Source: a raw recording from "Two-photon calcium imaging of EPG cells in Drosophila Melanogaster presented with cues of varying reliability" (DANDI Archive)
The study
The authors image head-direction (EPG, compass) neurons in Drosophila given cues of varying reliability, to ask how cue reliability shapes the head-direction signal and how cues are combined and learned.

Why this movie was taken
It is one of many recordings, not chosen for its content. A head-fixed adult female (fly 66, 60D05/GCaMP7f) walks on a ball while a bright stripe rotates around her in open loop, independent of her turns; its speed, direction and position are not in the file. Two-photon imaging of EPG neurons in the protocerebral bridge, which runs across the frame; each half maps the full circle of directions. GCaMP7f brightens with calcium. Top: fluorescence, mean of 12 planes. Bottom: same view, rise above each pixel's 20th percentile in the clip; leftover brain movement also shows there. 138 frames, 0-29.88 s, about 0.22 s apart, two volumes averaged per frame; in-plane motion corrected, smoothed, fixed contrast, possibly mirrored. No scale. Fly's cumulative heading (degrees), every 1 s from 0 to 27 s: 0 -30 -58 -85 -63 -81 -82 -108 -41 -21 21 -60 99 -105 -233 -298 -286 -318 -306 -320 -316 -317 -318 -318 -319 -319 -318 -318.

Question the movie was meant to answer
Where along the bridge is EPG activity over time while the stripe rotates, and does its position or strength change, including when the fly turns or stops turning?

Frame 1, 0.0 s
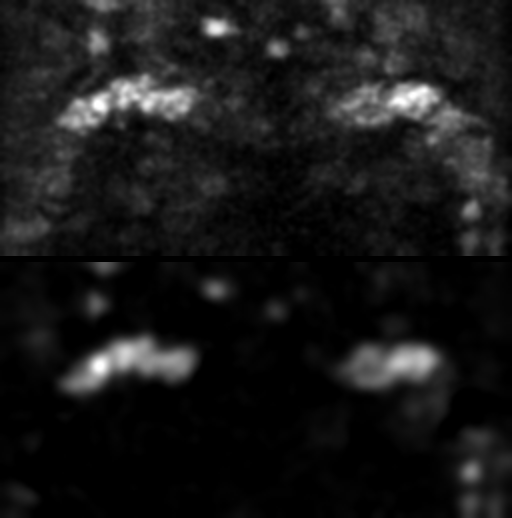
The EPG neurons form the fly's compass: each has dendrites in one wedge of the ellipsoid body and sends an axon to one glomerulus of the protocerebral bridge. Because each half of the bridge maps the full circle, one bump of activity on the ring should appear as two patches, one per half. In other work, local excitation and broad inhibition sustain this bump, Δ7 neurons shape it in the bridge, PEN neurons shift it when the fly turns, and GABAergic ring neurons anchor it to visual landmarks. Here the stripe rotates regardless of her turning, so visual input and self-motion can disagree, and the bump's position and strength may show which input dominates.

At the start, the compass already holds a bump. GCaMP7f reports high calcium in one stretch of neighbouring glomeruli per half, while the midline glomeruli and far lateral arms stay dim. The patch in the left half of the frame spans more glomeruli and peaks toward its lateral side; the other is shorter and also strongest laterally. The compact spots above the bridge are probably cell bodies or neurites, but the evenly repeated column below the right arm is probably a brain-movement or alignment artefact at the edge of the field. She is about to turn, by 30 degrees in the first second, but one frame cannot show whether the bump is moving.

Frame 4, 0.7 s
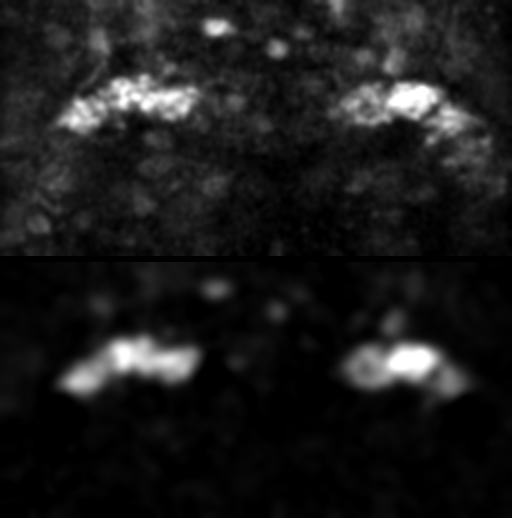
The bump starts to shift along the bridge as the fly turns. In the right half of the frame, the next, more lateral glomerulus has joined by 0.4 s and continues to brighten. In the left half, the peak moves medially from the lateral arm. Both patches therefore shift the same way across the bridge, as expected when one bump rotates on the ring, since each half repeats the same map in the same order.

The step is about a third of a glomerulus (roughly 15 degrees, with 45 per glomerulus), compatible with her turn of some 20 degrees, probably carried by PEN input. The stripe could be pulling it too. The old lateral edge stays bright, perhaps because the bump is broad or because GCaMP7f decays more slowly than it rises.

The bump also brightens, but the right half's peak gains almost all of its calcium signal in the first 0.2 s, just as the brain moves between frames, and then stays level. A real increase in EPG activity is therefore uncertain; the later lateral recruitment, which proceeds after the movement, is harder to explain that way.

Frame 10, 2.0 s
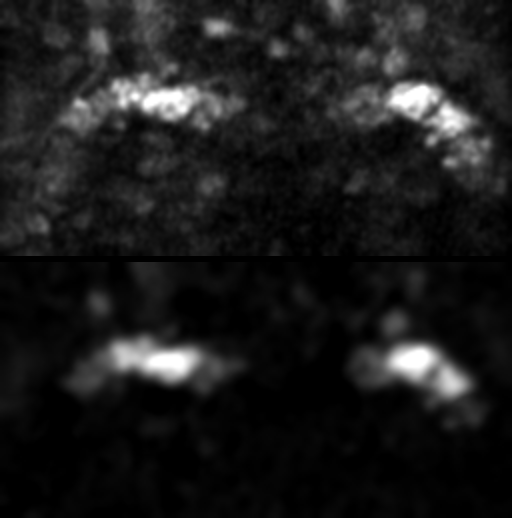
The bump keeps rotating in the same direction, and the compass now hands activity from one glomerulus to the next in both halves of the bridge. In the left half of the frame, the EPG axons at the lateral edge lose calcium mainly after 0.9 s, the peak passes to the medial neighbours, and fainter glomeruli toward the midline join by 2.0 s. In the right half, the medial glomerulus fades while the lateral one brightens and the next one out begins to respond.

The peak has moved by roughly one glomerulus or slightly less, close to her turn of about 40 degrees. This fits PEN-driven updating, but a stripe moving at similar speed could do the same. The lateral edge's gradual dimming over about a second is compatible with slow GCaMP7f decay, though the bump may also be leaving gradually. Two compact spots above the bridge dim as another brightens; if they are EPG cell bodies, they may follow their own preferred headings. Overall bump strength shows no clear change.

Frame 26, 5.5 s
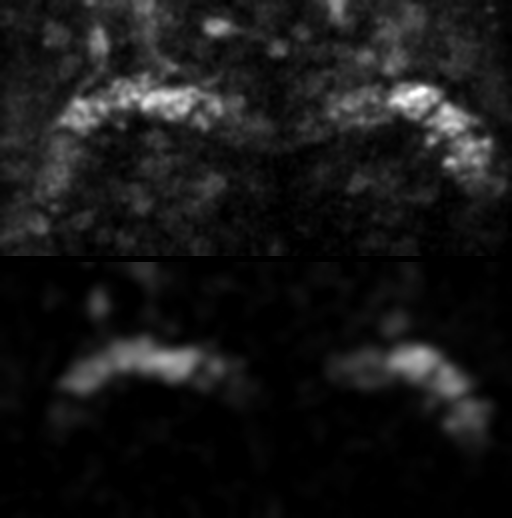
The compass follows the fly's turns back and forth, then steps back once more after her sampled turning has stopped, while growing weaker and broader. By 3.1 s, as her heading moves from -58 to -85 degrees, EPG axons in the outer glomerulus of the right half of the frame gain calcium. By 3.9 s the bump has stepped back by almost one glomerulus: that glomerulus dims, its medial neighbours brighten, and the lateral arm of the left half relights. She turns back by 22 degrees between 3 and 4 s. By 4.4 s the bump has shifted forward again, near her next turn in the original direction. A steadily rotating stripe would not easily cause these reversals, so self-motion input, probably through PEN neurons, is the better explanation for them.

At 5.2 s the bump slips back again by about one glomerulus in both halves and has mostly returned by 5.5 s, although her heading holds near -82 degrees. A turn between samples could drive this, but so could drift or conflict with the stripe, so self-motion does not explain every step.

From about 4.4 s the peaks dim and activity broadens onto the flanks. Weaker drive during slower movement, or cue conflict, could cause this. A bright spot above the bridge keeps its intensity, arguing against a focus shift.

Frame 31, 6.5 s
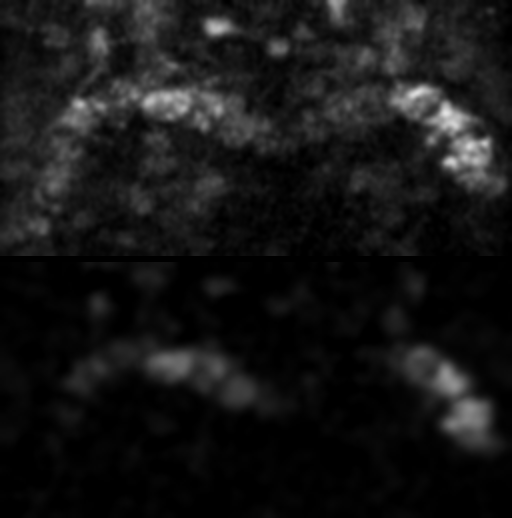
The compass roughly holds its position, then rotates forward again as the fly resumes turning, but further than her recorded turn. Until about 6.1 s, while her heading stays near -82 degrees, EPG activity keeps its broad profile and weakens slightly. Then the right-half peak passes from its brightest glomerulus to the lateral neighbour. By 6.5 s the next one out is about as active and the medial flank has nearly gone silent. The left half shifts the same way: its lateral axons lose calcium as a glomerulus toward the midline joins.

Her heading falls by 26 degrees between 6 and 7 s, so PEN drive probably contributes. Yet the bump advances by about one glomerulus, some 50 degrees, in less than half a second, so the stripe is probably pulling it in the same direction, or the bump is jumping between stable positions.

The right patch also narrows, consistent with inhibition suppressing its trailing flank, while the left stays broad and dimmer. Both trailing flanks drop markedly between 6.3 and 6.5 s, so slow GCaMP7f decay alone is a weaker explanation for the earlier second-long lingering; those neurons probably stayed partly active.

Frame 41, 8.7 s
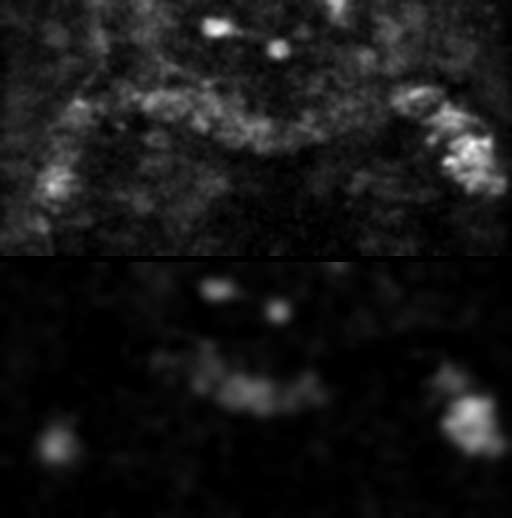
The compass steps back, recovers, then moves forward although the fly's recorded turn is in the opposite direction. By 7.4 s, as her heading climbs from -108 toward -41 degrees, the medial glomerulus of the right half of the frame regains calcium and the left peak sharpens away from the midline. This backward step is under one glomerulus, about half of what a 67-degree turn predicts, and by 7.9 s the bump has come forward again. Then, mostly between 8.3 and 8.7 s, it advances by another glomerulus: the left peak moves toward the midline and the right concentrates laterally. A separate glomerulus also lights in the left lateral arm while those between go quiet. This is probably one bump crossing the map's seam, since the two ends of each half represent neighbouring headings.

Her heading still rises from -41 to -21 degrees by 9 s, so self-motion alone does not readily explain either forward move. Stripe input through ring neurons could be pulling the bump, weakening self-motion as a general account, though a brief turn between samples could be missed. Two spots above the bridge brighten as the bump nears the seam; they may be EPG cell bodies tuned to this heading, or the focus may have shifted slightly.

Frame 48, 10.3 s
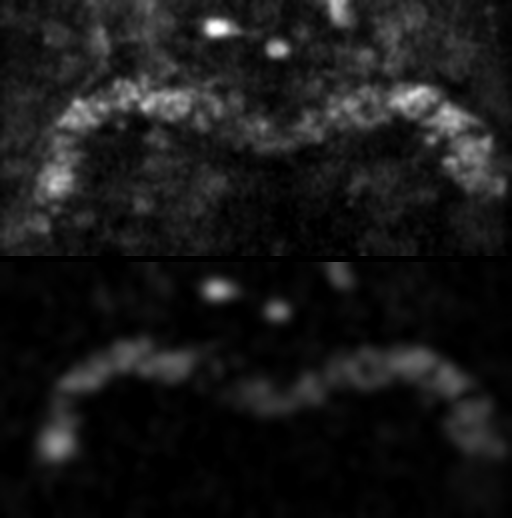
The compass holds a compact bump for about a second, then abruptly loses that focus as EPG activity spreads around most of the ring. Around 9.2 s the bump edges back slightly: the left lateral arm and the midline flank dim together, then both recover by 9.8 s. That coupling supports the idea of one bump straddling the map's seam. By 10.0 s the right half's medial neighbours gain calcium and the left peak broadens laterally. By 10.3 s the formerly dominant right lateral glomerulus has dimmed sharply and nearly all glomeruli carry moderate calcium.

The first recruitment is mostly backward, as expected from her turn from -21 to 21 degrees by 10 s, but her heading reaches -60 by 11 s, so a quick reversal probably follows. Fast bump motion blurred by slow GCaMP7f decay and two-volume averaging could produce this spread. Alternatively, stripe and self-motion inputs conflict, or broad excitation briefly outweighs inhibition. Spots above the bridge change little, making a large focus shift unlikely.

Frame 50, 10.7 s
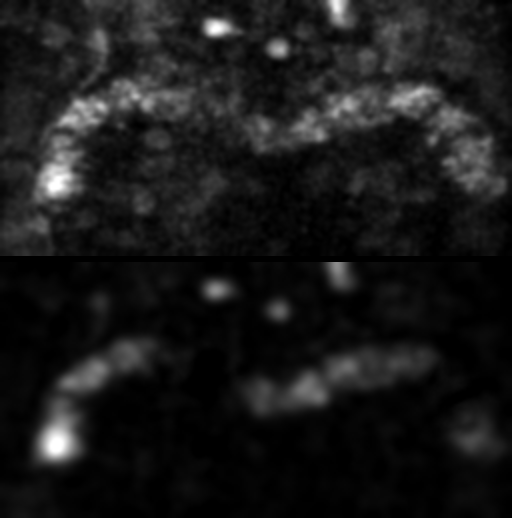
The compass regains a dominant peak, as EPG activity consolidates around a new position after spreading over most of the ring. The left lateral arm, already part of the bump at the seam, gains calcium at 10.5 s and brightens strongly by 10.7 s, while the left half's more medial glomerulus falls nearly silent. In the right half, activity drains from the lateral side and builds near the midline, so both halves change in step, as one ring bump requires. Recurrent excitation probably amplifies the favoured neurons while broad inhibition suppresses the rest, yet the right half remains broad and weaker.

The new peak lies about two glomeruli forward of the seam position held until 10.0 s, whereas reaching it backward would take about six. Its leading neighbours in the left arm brighten steadily, so a forward crossing of the seam is the simpler reading. Her recorded heading falls from 21 to -60 degrees by 11 s, a forward turn of similar size, so strong PEN drive is a good candidate. The stripe may add to it, and the intermediate spread probably reflects a fast move blurred by GCaMP7f and frame averaging, or brief competition between old and new positions.

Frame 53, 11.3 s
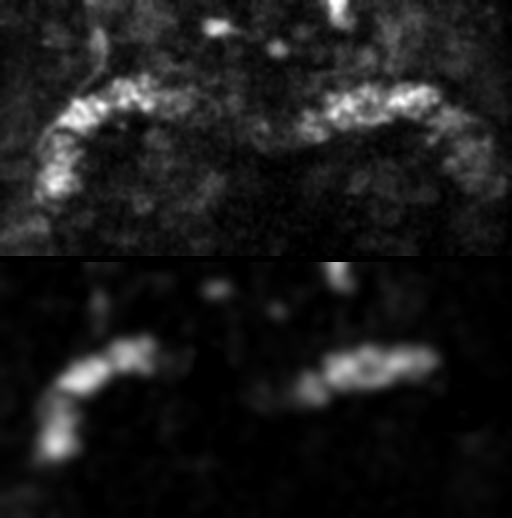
The compass keeps rotating forward, by about one glomerulus, and its right-half patch strengthens. In the left half of the frame, EPG axons in the medial neighbours gain calcium steadily, while the lateral peak stays strong until 11.1 s and drops by 11.3 s, leaving activity shared along the outer half. In the right half, the midline glomeruli fade as those farther out brighten. Meanwhile the far lateral right arm loses its remaining signal, as expected if it and the midline flank are neighbouring parts of one trailing edge across the map's seam.

This direction fits her turn from 21 to -60 degrees by 11 s, probably through PEN drive, though the stripe could help. The orderly passage from one glomerulus to the next continues the forward seam crossing. Her heading reaches 99 degrees by 12 s, yet the bump has not turned back by 11.3 s; either that turn starts later or the compass lags.

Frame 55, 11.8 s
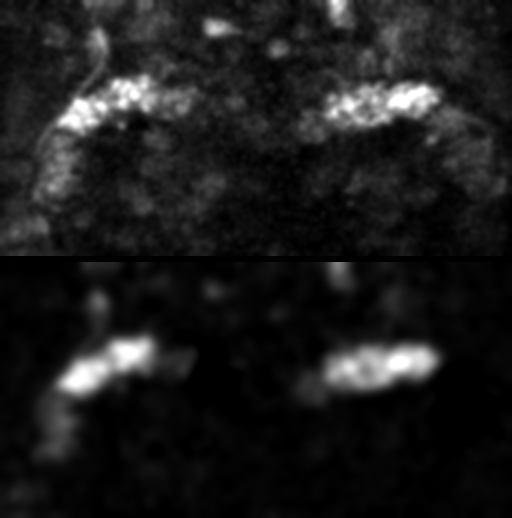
The compass sharpens its bump while its activity still moves forward, by about two-thirds of a glomerulus. In the left half of the frame, EPG axons in the lateral arm lose calcium steadily from 11.3 to 11.8 s, while the two glomeruli medial to them brighten to similar, higher peaks. In the right half, the midline-side flank fades and the more lateral glomerulus strengthens. The losses on the trailing flank and gains ahead are consistent with recurrent excitation favouring the new position while broad inhibition, probably including Δ7 output, suppresses the old one. Turning or stripe input could also raise the peak.

Her recorded heading climbs from -60 to 99 degrees between 11 and 12 s, yet the bump shows no backward shift. A delay alone now requires a very late, fast turn or a considerable lag, so stripe input opposing self-motion becomes more plausible. The spots near the midline dim while one above the left half brightens, as expected if they are EPG cell bodies with different preferred headings; a focus shift would not readily produce these opposite changes.

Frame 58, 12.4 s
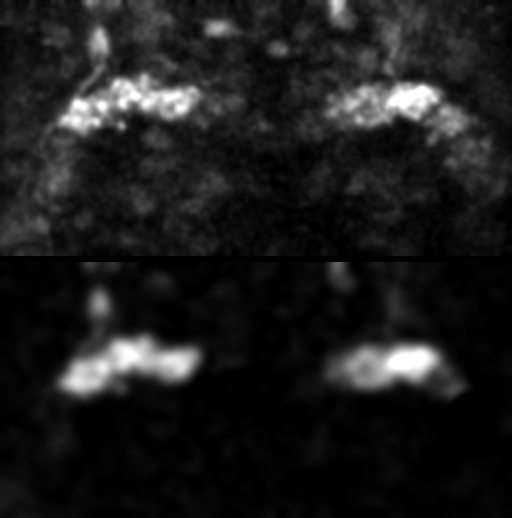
The compass keeps rotating forward by almost one glomerulus, and the advance speeds up near the end. Its trailing edge goes first: between 11.8 and 12.2 s the EPG axons in the left lateral arm and at the right half's midline edge lose calcium gradually. Its leading edge follows: the left half's next medial glomerulus rises slightly at 12.2 s, then nearly matches its neighbours by 12.4 s, when the next lateral glomerulus on the right also responds. The left patch now spans three glomeruli, as the older ones have dimmed only slightly.

The late recruitment fits renewed PEN drive, because her heading falls from 99 to -105 degrees by 13 s, though the stripe may contribute. The backward bump movement expected from her recorded swing to 99 degrees never appears, even after 12 s, so a simple delay is now less likely, and that sample may be a brief excursion or a tracking error. Yet even her net turn from 11 to 13 s, 45 degrees forward, is too small: the bump has already advanced about 90 degrees since 11 s. Something beyond recorded turning is probably moving it, and a stripe rotating in this direction is the leading candidate.

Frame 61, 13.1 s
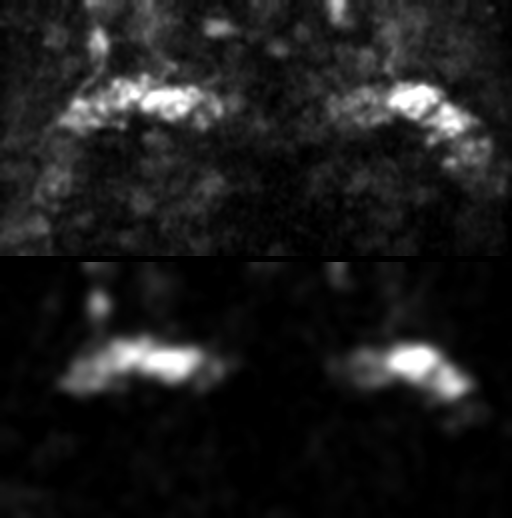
The compass continues rotating forward by about one glomerulus, in uneven steps. In the right half of the frame, EPG axons just lateral to the peak gain calcium by 12.6 s, pause at 12.9 s, then brighten again at 13.1 s as the next one out starts to respond. The left half matches: its peak settles on the more medial glomerulus, and a fainter one toward the midline joins at 13.1 s. The trailing flanks fade more gradually in both halves, from continuing inhibition, GCaMP7f decay or both.

The direction fits PEN drive, but a 204-degree fall between 12 and 13 s should carry the bump more than four glomeruli. It moves only about one and a half over that time, further support that the 99-degree sample was a brief excursion or tracking error, though the stripe may also be setting the bump's pace. The recruitment at 13.1 s may begin her next recorded turn, to -233 degrees by 14 s.

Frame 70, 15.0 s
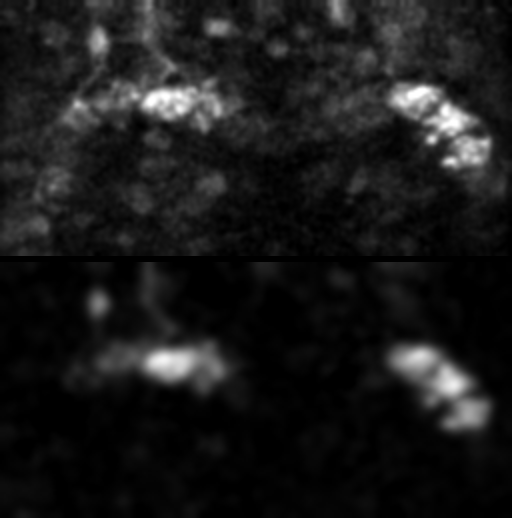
The compass stalls, then rotates forward by roughly one glomerulus or less, far less than the fly's recorded turn. Until 13.7 s the EPG bump barely moves. From 14.0 s the outermost active glomerulus in the right half of the frame gains calcium, and by 15.0 s the peak has passed from the most medial of the three active glomeruli to the middle one. The left half's midline-side glomerulus brightens modestly as its lateral arm fades. The trailing flanks drop most sharply between 14.8 and 15.0 s, probably because inhibition silences them, and the peaks dim somewhat.

The direction fits PEN drive, but her heading falls from -105 to -298 degrees between 13 and 15 s, enough for over four glomeruli. The recruitment at 13.1 s therefore did not begin a matching rotation. This second undershoot, now during a turn with no sampled reversal, makes tracking error a less sufficient explanation than I suggested. Stripe input through ring neurons may be holding the bump back, or self-motion may be moving it with low gain.

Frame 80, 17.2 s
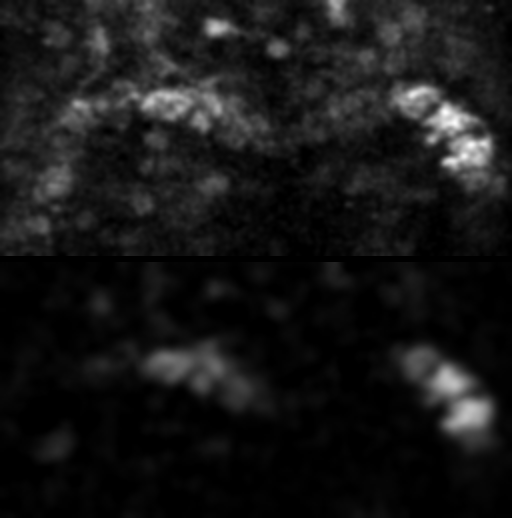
The compass widens backward, then rotates forward by about one glomerulus, with steps that match the fly's small turns better than those from 12 to 15 s. By 15.7 s EPG axons on both trailing flanks, the left lateral arm and the right half's midline side, regain calcium, and the right peak returns to its medial glomerulus. Her heading rises by 12 degrees from 15 to 16 s, so weak backward PEN drive is plausible, though stripe input could also broaden the bump.

From 16.1 s the flanks fade, a glomerulus nearer the midline joins on the left, and the right peak passes outward, fitting her 32-degree turn from 16 to 17 s. The earlier undershoot therefore need not reflect a constant low gain.

By 17.2 s the left patch has dimmed sharply while the right stays strong. The same imbalance accompanied the bump at this position near 7 s, so the glomeruli close to the midline probably give a dimmer signal than their lateral partners; the left-half drop is mainly a change of place, and only weak evidence for a weaker bump. The spots above the midline brighten again as the bump nears the heading at which they brightened before.

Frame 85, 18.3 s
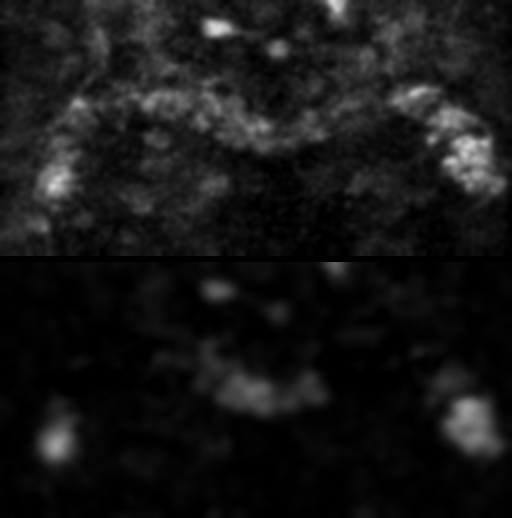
The compass briefly reverses, broadens, then advances to the map's seam. By 17.7 s the right-half peak has passed from its outer glomerulus to the medial neighbour and the left flank widens laterally, about half a glomerulus backward, fitting weak backward PEN drive as her heading rises from -318 to -306 degrees by 18 s. At 17.9 s weak activity reaches the left lateral arm and glomeruli approaching the right midline. EPG axons at the former peaks then lose calcium quickly. By 18.3 s activity is concentrated at both lateral ends and around the midline, probably one bump straddling the seam.

The peak passes in order to the neighbouring glomeruli, toward the midline on the left and toward the lateral end on the right, so the bump moves forward by about one and a half glomeruli. The faint spread on the far side only flickers and never becomes the peak, so a sweep the long way around is unlikely. Her sampled turns of about 12 to 14 degrees are too small for this move. Stripe input probably pulled the bump, with inhibition then silencing the old position. Spots above the bridge brighten slightly, but a focus shift alone would not produce these opposing changes.

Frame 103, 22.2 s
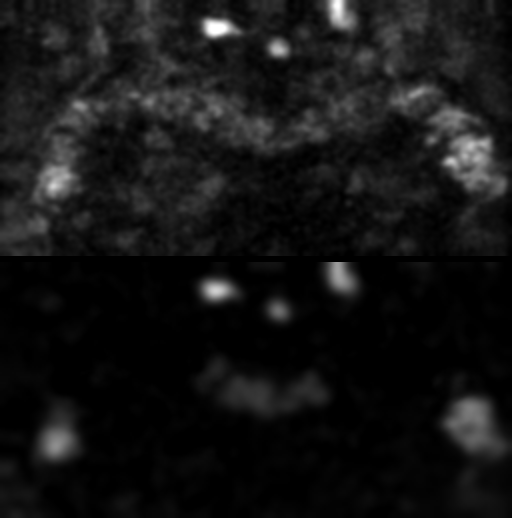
The compass first rocks back, then settles and holds one heading once the fly nearly stops turning. By 19.0 s the right half's patch extends to the glomerulus medial to its lateral end, the left half's midline patch spreads away from the midline, and the left lateral arm dims: about half a glomerulus backward, although her sampled heading falls by 14 degrees. By 20.3 s the bump has returned forward, and it then stays put across the map's seam while her heading changes by only 1 or 2 degrees.

Recurrent excitation with broad inhibition probably holds it there without PEN drive. If the stripe is still rotating, it is not carrying the bump along, so I leaned too heavily on stripe pull at 18.3 s.

From 19.0 s the bridge patches gradually dim, probably because movement-related drive falls. The spots above the bridge stay bright or brighten, arguing against general bleaching. They also brightened near the seam at 8.7 s, so they may be EPG cell bodies tuned to this heading.

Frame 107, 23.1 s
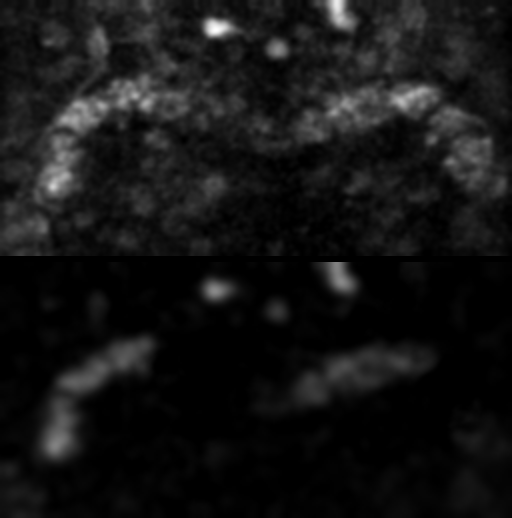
The compass rotates forward by about one to two glomeruli while the fly is not turning: her sampled heading stays at -318 or -319 degrees from 22 to 24 s. The bump holds until 22.5 s. From 22.7 s EPG axons in the left half gain calcium medial to the lateral arm, and activity in the right half spreads from the midline outward, both strengthening through 23.1 s. The left half's midline side and the right half's lateral end fall almost silent together, as expected if they are one trailing edge across the map's seam.

PEN turning signals are therefore an unlikely cause. Stripe input through ring neurons is the stronger candidate, though spontaneous drift or an unsampled turn is possible. I discounted the stripe too readily at 22.2 s; it may pull the bump intermittently. The patches are broad, with the left lateral arm still strong, so activity has spread forward as well as shifted, probably because inhibition has not yet cleared the older neurons. The spots above dim slightly, weakly supporting tuning to the former heading.

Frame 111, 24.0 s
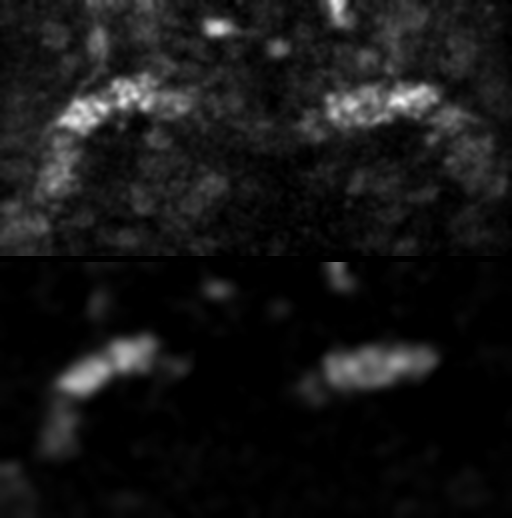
The compass commits to its new heading, moving forward by about one glomerulus and sharpening while the fly still is not turning (-318 to -319 degrees). It first slips back slightly: at 23.3 s the EPG axons in the left lateral arm brighten and both halves' forward glomeruli dim. By 23.6 s the balance flips. The two glomeruli medial to the left arm gain calcium and keep strengthening, while the right half's midline side fades and its middle glomeruli brighten. By 24.0 s the left arm is dim and a faint glomerulus toward the midline joins.

This backward slip and fast switch look like competition between old and new positions, with recurrent excitation favouring the winner and inhibition clearing the other. Stripe input through ring neurons probably biases it, though spontaneous drift remains possible. The bump brightens, but partly because these glomeruli give more signal than those at the seam: at the same position near 11.8 s, while she was turning, it was clearly stronger. Reduced turning therefore remains a good explanation for the dimming at 22.2 s; forward walking is unknown. The spots above keep dimming as the bridge brightens, further supporting tuning to the former heading.

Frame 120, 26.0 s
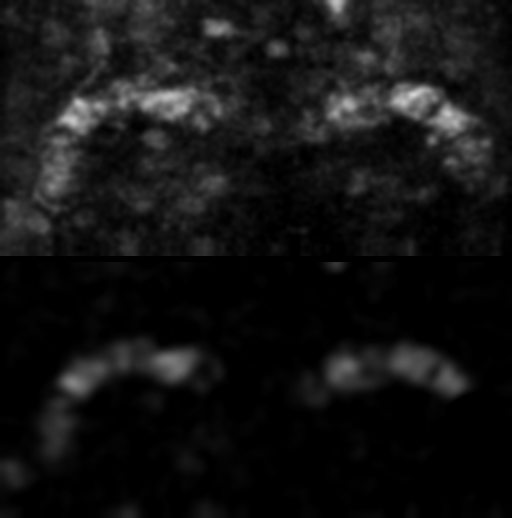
The compass moves forward by about another glomerulus, then spreads and weakens, all while the fly's sampled heading stays at -318 or -319 degrees. In the left half, the EPG axons next toward the midline gain calcium from 24.4 to 24.9 s as the lateral arm fades. In the right half, the peak passes outward by 24.9 s, and the next lateral glomerulus joins from 25.3 s. Continued forward motion without turning strengthens the case for stripe input through ring neurons, although internal drift remains possible. The 24.0 s heading was therefore a stage in this movement, not a final commitment.

After 24.9 s the peaks dim, yet the trailing neurons stay active and the left arm partly returns. By 26.0 s each half has two maxima with a dip between, most clearly on the left. Weak inhibition may be letting old and new positions coexist, but the halves' profiles do not match exactly, so a small focus shift may contribute. The spots above fade further, as expected if they prefer the former heading, though this no longer separates tuning from general dimming.

